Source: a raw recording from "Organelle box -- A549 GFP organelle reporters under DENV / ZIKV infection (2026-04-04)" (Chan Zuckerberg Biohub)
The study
Live A549 human lung adenocarcinoma lines, each carrying one GFP-tagged organelle marker, were imaged in 3D every 6 h on a spinning-disk confocal, either uninfected or infected with Dengue or Zika virus. For this marker there is one well per condition, with nine fields in each.

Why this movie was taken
It is one uninfected control field (well D4), for comparison with Dengue (D5) and Zika (D6) fields shown with the same layout, scale and contrast. Left: GFP-tagged PEX3, a peroxisome marker, as a maximum projection that may not span the whole cell depth; gamma is 0.7 and the brightest parts can saturate. Right: label-free phase of the same field, one plane, reconstructed from brightfield. There are only 5 frames, at 0, 6, 12, 18 and 24 h after the first; in the infected wells filming began a few hours after virus was added. Scale 0.352 µm per pixel. Cells can move, divide or detach unseen between frames. Bleaching, drift and focus are not corrected. No nuclear or infection channel is shown. Fields of one well may overlap and are not independent replicates.

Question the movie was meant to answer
Without virus, how do the PEX3-GFP signal and the cells' number, shape and arrangement compare across 24 h, if they change at all?

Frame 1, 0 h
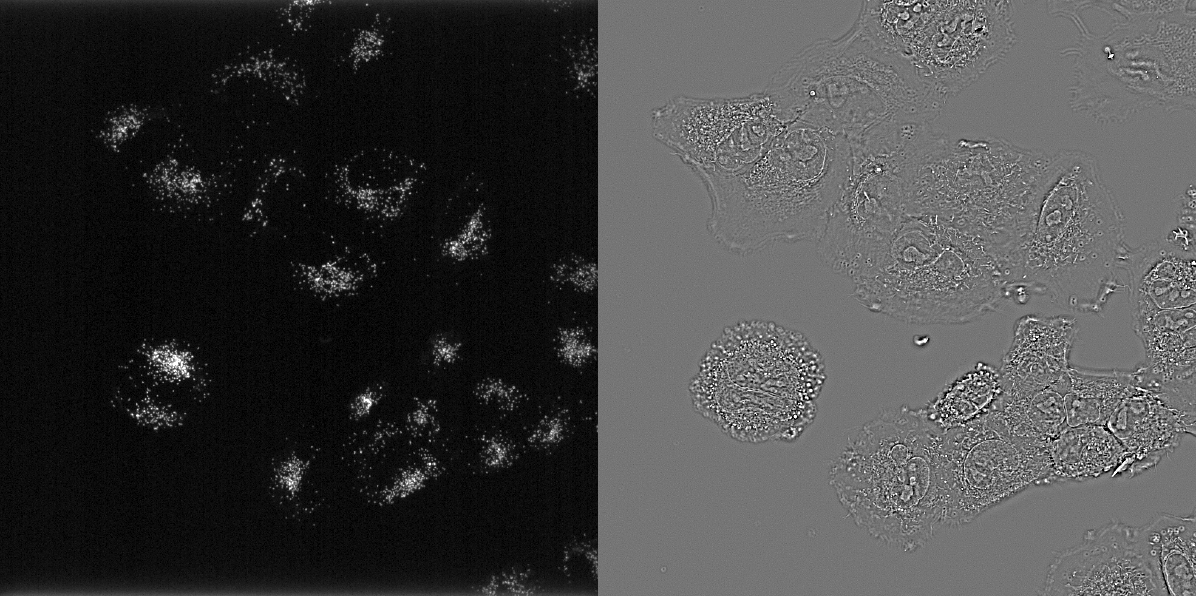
These A549 cells, a lung adenocarcinoma line, carry GFP on PEX3, a peroxisomal membrane protein. PEX3 docks the chaperone PEX19 so that newly made membrane proteins can insert, which makes it central to building peroxisomes. In human cells these organelles oxidise very-long-chain fatty acids, help make ether lipids, handle hydrogen peroxide and host some of the antiviral adaptor MAVS. In other work, dengue and Zika capsids bind PEX19 and lower peroxisome number, although for Zika capsid the loss did not depend on that binding (PMC8874546). This uninfected well shows how much the population changes through growth, movement and turnover alone.

At the start, the cells sit in loose epithelial islands covering roughly half the substrate, so they have room to spread and divide. Most are flat and well attached, with visible nuclei. PEX3-GFP lies in many separate puncta, as expected for peroxisomes, mostly gathered to one side of each signal-poor nucleus and thinning toward the edges. Amount and layout already differ between cells: some have compact clusters, others sparse arcs, probably reflecting differences in expression, peroxisome number and cell thickness. One isolated, round-outlined unit with a granular rim holds two elongated nuclei lying side by side, flattened against each other along a nearly straight line. A PEX3 cluster sits on the outer side of each, one with roughly three times the signal of the other. With nuclei already formed, it is past mitosis: either two closely pressed cells, perhaps recent daughters, or one binucleate cell.

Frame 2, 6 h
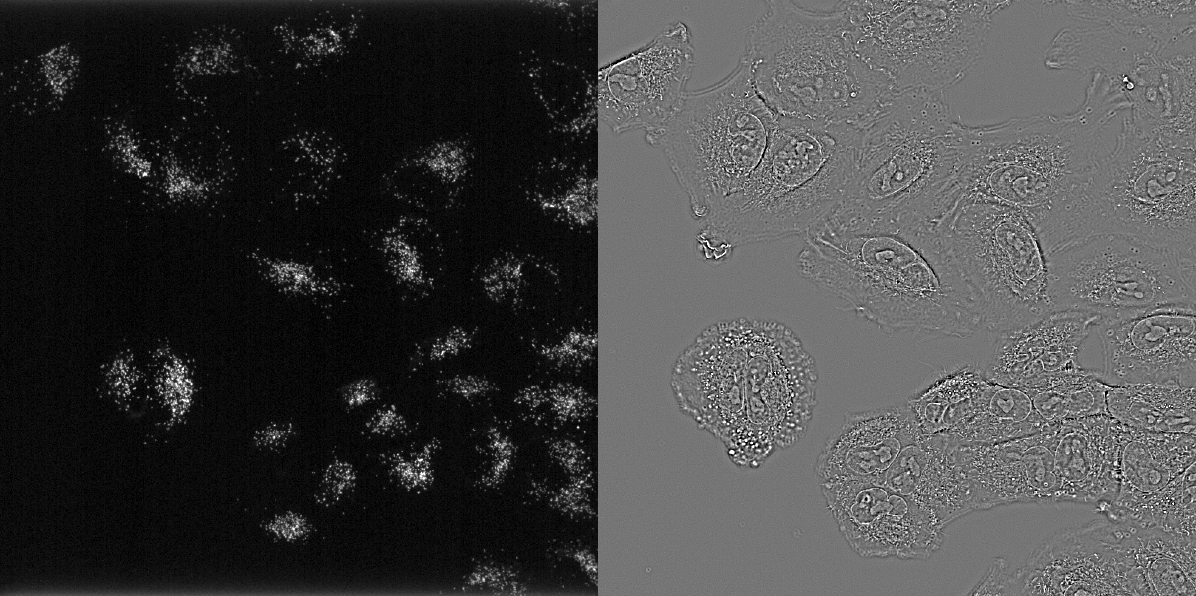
Over these six hours the A549 cells move, spread and probably multiply, while their peroxisomes keep the same basic organisation. Cells now cover about 69% of the field, up from about 54%, and more PEX3-GFP clusters occupy it, especially along its right side, where the islands have grown closer together; a shift of the view by only about 5 µm explains little of this. At the free end of the lower island, three nuclei and three compact clusters lie where fewer were evident before. Division probably contributed, but cells also migrated in, and the six-hour gap hides individual lineages.

PEX3 remains in discrete puncta beside nuclei, with similar variation between cells. If cells divided, daughters would have inherited peroxisomes and later rebuilt their number by growth and fission; more clusters therefore need not mean more peroxisomes per cell.

The isolated pair of nuclei has turned as a unit by about 80° (or further the other way) while staying in nearly the same place; its outer edge now bears a lobe. Both the straight interface between the nuclei and the two unequal PEX3 clusters have turned together, still about 19 µm apart. In other epithelia, small colonies can rotate collectively (PMC9943890), so this could be a turning cell pair. The lines between the nuclei may be pressed nuclear envelopes, a cell boundary or both, so a binucleate cell remains possible.

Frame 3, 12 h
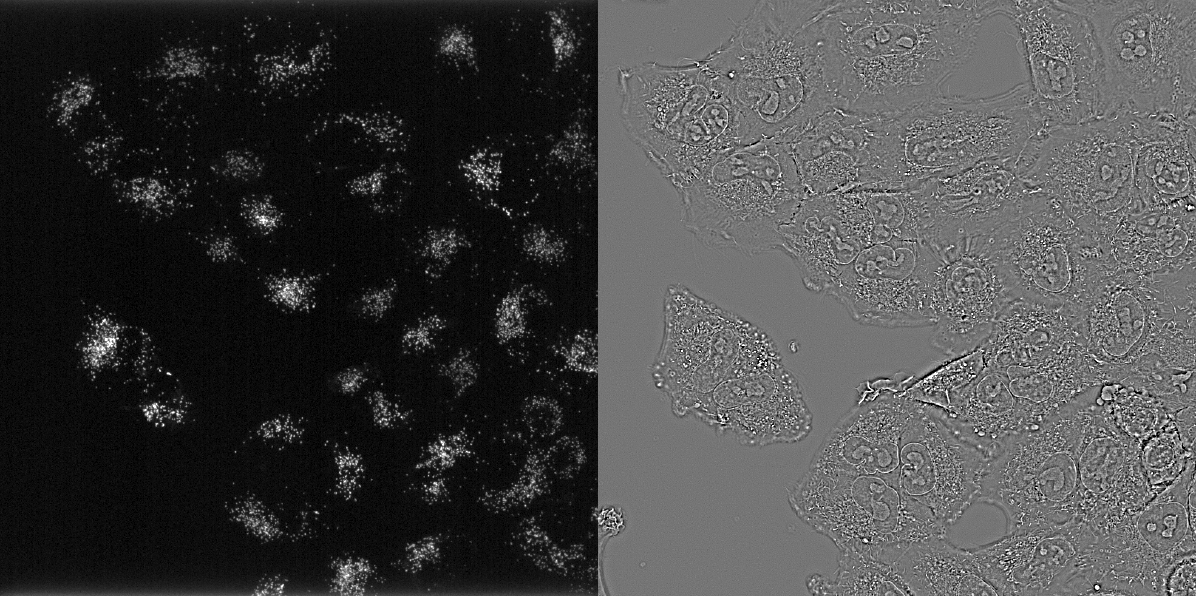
The A549 cells are closing up into a more continuous sheet: the upper and lower islands now meet along much of their length, leaving only small enclosed gaps and the open side around the isolated pair of nuclei. Cells cover about 78% of the field, up from 69%, and PEX3-GFP clusters increase by about a quarter. Cell number and covered area therefore rise together; packing within the sheet tightens only slightly, within the error of such counts. Division and inward migration probably both add cells.

Peroxisomes remain separate puncta, mostly beside nuclei, with no general loss or fusion into large bodies. Two neighbouring cells near the lower right show hollow rings of puncta around what look like intact nuclei. Their compact, strongly outlined shapes, one with blebs beside it, could reflect recent division, crowding or stress. Another rounded cell is cut off by the frame edge, and no mitosis is clear.

The isolated pair has become elongated and angular and has turned again. Its two nuclei now only touch at an angle, and its PEX3 clusters lie about 30 µm apart, up from 19 µm, each beside its own nucleus and still unequal. The two halves are separating their contents, which fits two attached cells spreading apart, although no clear boundary excludes one binucleate cell.

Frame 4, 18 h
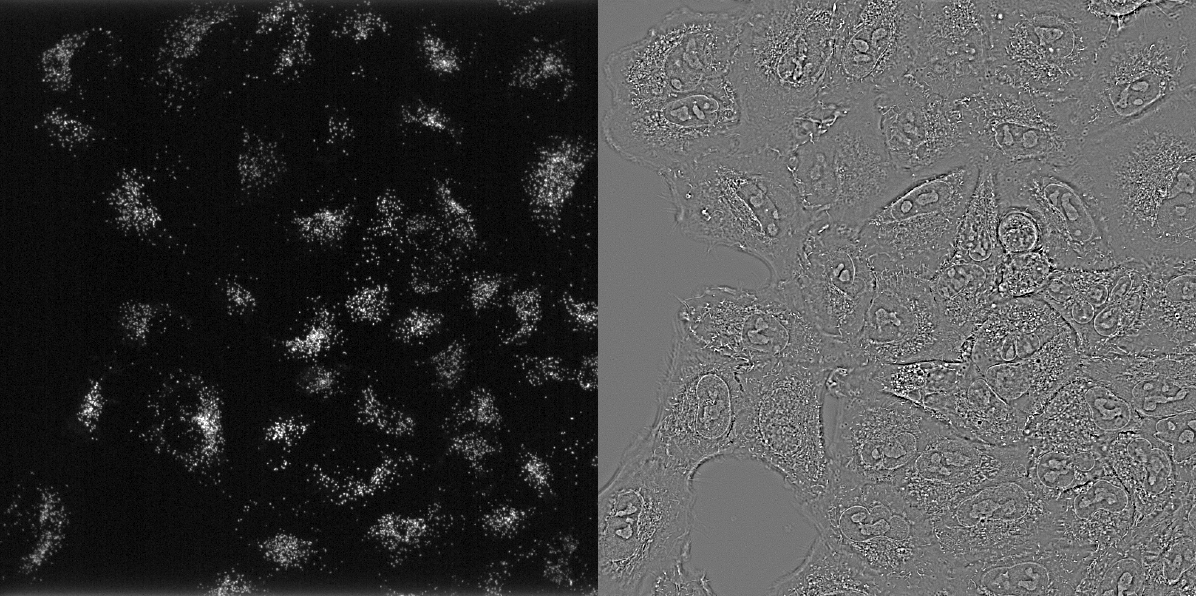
The A549 sheet is closing its remaining spaces by migration and spreading, probably helped by division; about 90% of the field is now covered. The opening inside the upper island has filled, and cells now bridge the gap to the formerly isolated pair. Cells there enclose much of a bay of bare substrate, while another cell lies at the lower left, where almost none was before.

Near where the isolated pair stood, two cells with a visible boundary now join the sheet. Their PEX3 clusters are about 40 µm apart, up from 30 µm, and still differ about 2.5-fold in signal, with nearly the same combined amount as the pair had. They are therefore probably the same two partners, which favours two separate cells over one binucleate cell, though the six-hour gap leaves identity unproven. The richer cell spreads its PEX3 puncta in a wide arc around a sparse centre, with a dense patch on one side; the other holds a compact cluster.

In the crowded middle, a small, sharply rounded cell, about 14 µm across, holds a ring of dim PEX3 puncta around a sparse centre, against a granular neighbour with blebs and scattered puncta. The rounded cell could be mitotic, or detaching and dying. Elsewhere, peroxisomes remain discrete and mostly perinuclear, with no general loss.

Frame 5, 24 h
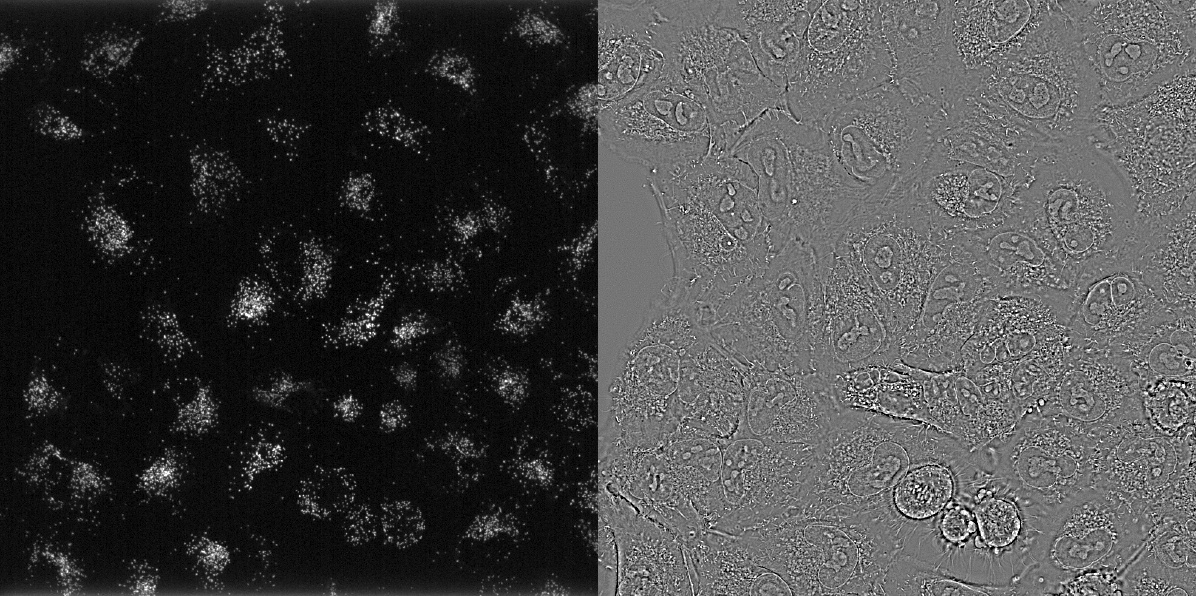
The A549 cells have nearly closed their sheet, now covering about 97% of the field: flat cells fill the lower-left bay, and the main bare substrate left lies along the left edge. Spreading and migration probably did most of this, with division adding cells.

Near the lower right, three cells have rounded up, about 21, 17 and 12 µm across. Fine radiating fibres around them look like retraction fibres, which anchor rounded mitotic cells but also form when interphase cells lose adhesion (PMC10165398). In the largest cell, PEX3 puncta lie around a sparse centre, where a band of coarse granules could be condensed chromosomes; mitosis is likely there, though no chromosomes are labelled. The second has puncta throughout and no clear chromosome band, so it may be mitotic or simply rounded. The smallest also carries puncta but is blebbing, and could be dying. The rounded cell seen at 18 h is no longer evident, its fate unknown.

Over 24 h, PEX3 clusters in this uninfected field nearly doubled as the covered area did, so cells filled open space more than they packed tighter. Peroxisomes stayed discrete and mostly perinuclear, with variable layouts. Detected puncta rose about twofold, in step with the clusters, and clusters kept nearly the same brightness, so there was no general loss. Peroxisome number per individual cell was not measured.

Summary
PEX3 helps bring newly made membrane proteins into peroxisomes, so PEX3-GFP marks these separate organelles as they are carried, shared out at division and rebuilt in growing A549 cells. At 0 h the cells formed loose islands covering about half the substrate. By 6 h the islands had moved closer together, more cells occupied the field, and an isolated pair of nuclei had turned as a unit. By 12 h the islands met along much of their length, and the pair's nuclei and PEX3 clusters were drawing apart. By 18 h cells had bridged to the pair, which now looked like two cells, and enclosed a bay; flat cells had filled it by 24 h, when about 97% of the field was covered. Migration, spreading and probably division drove this closure. At 24 h the largest of three rounded cells was probably mitotic, although no division was followed from start to finish. Throughout, peroxisomes stayed as puncta, mostly beside or around nuclei, in compact clusters, arcs or rings that varied from cell to cell. A growing population thus kept its basic peroxisome organisation.

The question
The movie answers this largely for the field, less so for single cells. Islands merge into a nearly closed sheet: covered area rises from about 54 to 69, 78, 90 and 97%, and PEX3 clusters nearly double. Clusters per covered area change little overall, so cells fill space more than they pack tighter. Clusters are not exact cell counts, and division and immigration cannot be separated. Most cells stay flat; clear rounding is limited to a few cells, mainly at 18 and 24 h. PEX3-GFP remains punctate and mostly perinuclear. Detected puncta rise about twofold, in step with clusters, and mean cluster brightness falls by only about 5%, so general loss is not seen; two other fields of this well behave similarly. Small changes per cell are unresolved, because bleaching, focus and projection depth also affect the signal. Fields of one well cannot show well-to-well variation, and this uninfected field alone cannot show a viral effect.

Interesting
1. The isolated pair has two nuclei pressed together at 0 and 6 h, turns, then separates into what look like two bounded cells by 18 h. Its PEX3 clusters differ 2.3- to 3.4-fold in signal throughout, while their combined signal stays within about 8%. This may be two daughters that inherited peroxisomes unequally, unrelated neighbours with different expression, or a binucleate cell. Two cells are favoured; unequal inheritance has low confidence. Filming every few minutes with DNA and membrane markers, counting peroxisomes per daughter, would test this.

2. Rounded cells at 18 and 24 h have PEX3 puncta spread through or around the cell body, unlike most flat neighbours. In dividing HeLa and HEK293 cells, peroxisomes gather around the spindle poles (PMC2633614); no such two-pole pattern is evident here. The stage may be too early, A549 cells may differ, or rounding may simply stack puncta in projection. Mitosis is likely only in the largest cell. Labelled chromosomes and microtubules with 3D tracking would separate these.

3. Some broad cells have wide PEX3 arcs, while many small, crowded cells have compact clusters (0, 12 and 18 h). Cell spreading may influence peroxisome placement along microtubules. Confidence is low, since this was judged by eye and cell thickness also matters. Micropatterned cells of fixed area, with and without microtubule disruption, would test it.

